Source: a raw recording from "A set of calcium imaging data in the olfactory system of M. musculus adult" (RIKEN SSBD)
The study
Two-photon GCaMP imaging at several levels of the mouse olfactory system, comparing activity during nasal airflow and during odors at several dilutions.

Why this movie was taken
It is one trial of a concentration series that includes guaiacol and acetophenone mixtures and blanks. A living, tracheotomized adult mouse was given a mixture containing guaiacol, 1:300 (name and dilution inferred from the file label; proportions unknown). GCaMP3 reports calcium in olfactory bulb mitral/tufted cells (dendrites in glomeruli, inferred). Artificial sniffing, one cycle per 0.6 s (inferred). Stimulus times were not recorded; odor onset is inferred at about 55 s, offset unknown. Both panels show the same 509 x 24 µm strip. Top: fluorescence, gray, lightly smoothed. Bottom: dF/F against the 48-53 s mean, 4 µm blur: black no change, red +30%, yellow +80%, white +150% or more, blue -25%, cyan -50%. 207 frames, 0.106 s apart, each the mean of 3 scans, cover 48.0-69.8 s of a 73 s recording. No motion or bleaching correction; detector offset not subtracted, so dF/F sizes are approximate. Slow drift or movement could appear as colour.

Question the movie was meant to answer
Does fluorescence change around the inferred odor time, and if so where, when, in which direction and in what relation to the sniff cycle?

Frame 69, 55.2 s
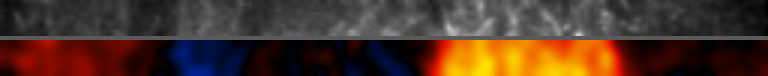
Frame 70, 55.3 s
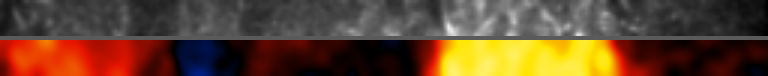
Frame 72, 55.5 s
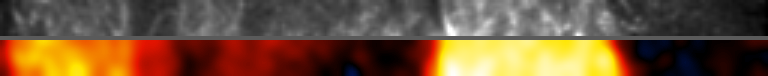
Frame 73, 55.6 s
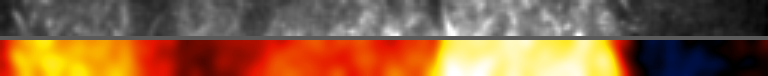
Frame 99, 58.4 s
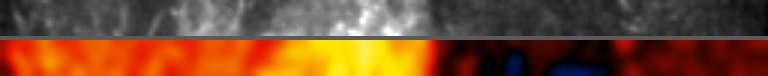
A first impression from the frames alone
The glomerulus that responds first and most strongly fires one unrenewed burst, then loses even its airflow rhythm. Seen: the third glomerulus rises from a trough at about 55.0 s to about +120% by 55.7 s. It then decays almost smoothly to baseline by 58.5 s, while the first tuft is re-excited on every sniff until 61.1 s. It goes on to sit about 13% low without sniff ripple until about 64.6 s, some 3 s after the other responders end. Established: strong stimulation can inactivate spiking in sensory neurons, and periglomerular inhibition can restrain tufts. Inference: fastest onset, largest response, earliest stop and loss of mechanical drive could all follow if a high-affinity receptor drove its sensory axons into depolarization block or deep adaptation. The odor code would then contain an active-then-silent channel. Feedforward inhibition or afterhyperpolarization remain alternatives.

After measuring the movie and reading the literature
First, strongest glomerulus fades early, then goes quiet
In one mouse, the smell-processing unit that answered an odor first and most strongly faded within about six artificial sniffs and, in three of four odor trials, stopped following even the plain airflow rhythm while its neighbours were still responding; the cause was not tested.

What cannot be tested comes first: no sensory-axon or glutamate signal was recorded, each condition has one trial in one mouse, and odor duration did not vary. Cause is therefore inferred.

What is seen is solid. In the guaiacol 1:300 trial glomerulus D rose before its neighbours, peaked highest, and was back at baseline by 58.6 s, while the larger tuft stayed strongly driven until about 61 s. Its 0.6 s airflow ripple fell about tenfold, from 13% to 1-2%, and returned to 15%. Three sub-regions agree, window length hardly matters, movement was at most 0.6 pixel, and neighbours kept their rhythm. Frame averaging cannot explain it, since the same processing shows the rhythm before, after and in the blank.

Two of the reader's phrases need correcting. D was re-excited on each sniff in about six shrinking steps. And losing the rhythm is not peculiar to D: it occurs in 10 of 12 odor trials of glomeruli B, C and D. In B and C it starts around or after odor end, in tufts that had pulsed normally. What is peculiar to D is losing it during odor, in 3 of 4 odor trials; at guaiacol 1:2700 D remains sniff-pulsed and goes quiet only as the odor ends. The blank shows none of this.

In D, quiet time lengthens with peak: 2.0, 5.8, 5.6 and at least 9.4 s for peaks of 227, 264, 289 and 379%. Other results cut against a simple rule. B was driven above 200% by acetophenone without collapsing and was quiet for less time at the higher dose. A also faded early with acetophenone yet kept pulsing. D tied with A at the weakest guaiacol. Return in three of D's four trials fits timing from odor end or from odor onset equally; the fourth did not return in view.

I favour adaptation of sensory input (about 0.55), because odor and airflow responses fail together and are thought to share sensory transduction (established knowledge, not measured here). Inhibition in the bulb (0.25) and an after-effect scaled to excitation (0.13) remain open. Depolarization block is possible but unsupported over ordinary adaptation, as the decline is gradual.

The nearest paper opened, PMC8059884, already reports the change from sniff-pulsed to strongly adapting drive at higher concentration with weaker inhalation coupling. A probable older precedent and the likely source paper could not be read. What may be new is only the measured loss and return of the airflow rhythm, earliest in the first-responding glomerulus. Imaging sensory axons together with dendrites, with varied odor duration, would decide.

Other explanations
1. Intraglomerular or lateral inhibition of the tufts (about 0.25). For: D sinks below its ripple trough while neighbours are active; blocking ionotropic glutamate receptors abolished suppressive mitral/tufted responses and modestly reduced adaptation of glutamate input. Against: silence lasts seconds after neighbours' last odor sniff; suppressed mitral/tufted signals usually come with reduced glutamate. Not excluded.

2. Afterhyperpolarization or another after-effect in mitral/tufted cells that scales with excitation (about 0.13, raised after checking). For: undershoot, rebound, longer silence after larger peaks in D, silence after odor end in B and C. Against: D's loss begins while odor continues, and a FIXED pause is disfavoured (burst-to-recovery 2.0, 5.6, 5.8 s). A scaled one is not excluded.

3. Depolarization block of sensory axons (about 0.15, within the best explanation). For: linked to strongest drive. Against: gradual decline; B strongly driven without it. Ordinary adaptation fits equally.

4. Receptor inhibition or mixture antagonism after fast excitation (about 0.05). Stimuli are labelled mixtures; untestable here.

5. Motion, focus, bleaching, saturation, airflow fault (under 0.02). Against: 0.6 px shift or less, ripple persists in B or E, signal recovers, blank is normal.

RECOVERY CLOCK. In the 3 D trials that recover, return is 2.0-3.3 s after odor end and about 7.8-9.1 s after onset. Both spread by about 1.3 s, so odor-end timing is not shown; the fourth never recovers in view.

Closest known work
NEAREST OPENED: PMC8059884 (Moran et al. 2021; passages). Glutamate onto mitral/tufted dendrites goes from inhalation-driven transients at low concentration to highly adapting at higher concentration, with less inhalation coupling; suppressed calcium comes with reduced glutamate. Same: concentration-dependent pulsed-to-adapting change. Left as new: the measured loss and return of the odor-free airflow rhythm, earliest in the first-responding glomerulus.

PMC6666444 (Lecoq et al. 2009, 'Peripheral adaptation codes for high odor concentration in glomeruli'): NOT opened, not in the open collection; title and citations only. Possibly closer than the above.

PMC11908152 (passages): more sensitive mitral/tufted glomeruli are more non-monotonic, modelled by inhibition, stated not to be rapid adaptation. Supports the inhibition rival.

PMC4585128 (passages): habituation after 30 s odor attributed to peripheral adaptation; minutes, not seconds.

PMC8578712 (passages): multisynaptic pathways modestly suppress drive across inhalations; suppressive responses persist under GABA-B block.

PMC8474650 (passages): argues the bulb contributes to adaptation.

PMC7378796 (passages): sniff-locking of sensory and bulb neurons; no odor-induced loss in passages read.

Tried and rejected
Rejected: motion/focus, saturation, duplicated frames, airflow interruption; 'one unrenewed burst'; 'silence unique to D' (10 of 12 B/C/D odor trials); a fixed post-burst pause. Withdrawn from my first draft: that recovery is timed from odor removal, since constant odor duration makes onset and end timing inseparable, and that dose grading holds generally (B runs the other way).

Averaging or projection: each frame averages 3 scans (0.106 s), which resolves the 0.6 s cycle; the ripple is seen before, after, in neighbours and in the blank with the same processing, so averaging did not erase it. Window length (1.2-2.4 s) moves D times by 0.3 s at most for the main trial. The strip is one thin plane of 24 µm and may mix cells of a glomerulus; opposing phases in unresolved cells could cancel, although three sub-regions lose the rhythm together and the mean falls. The excerpt ends at 69.8 s and censors 3 silences. Raw brightness was not compared between movies because display scaling may differ.

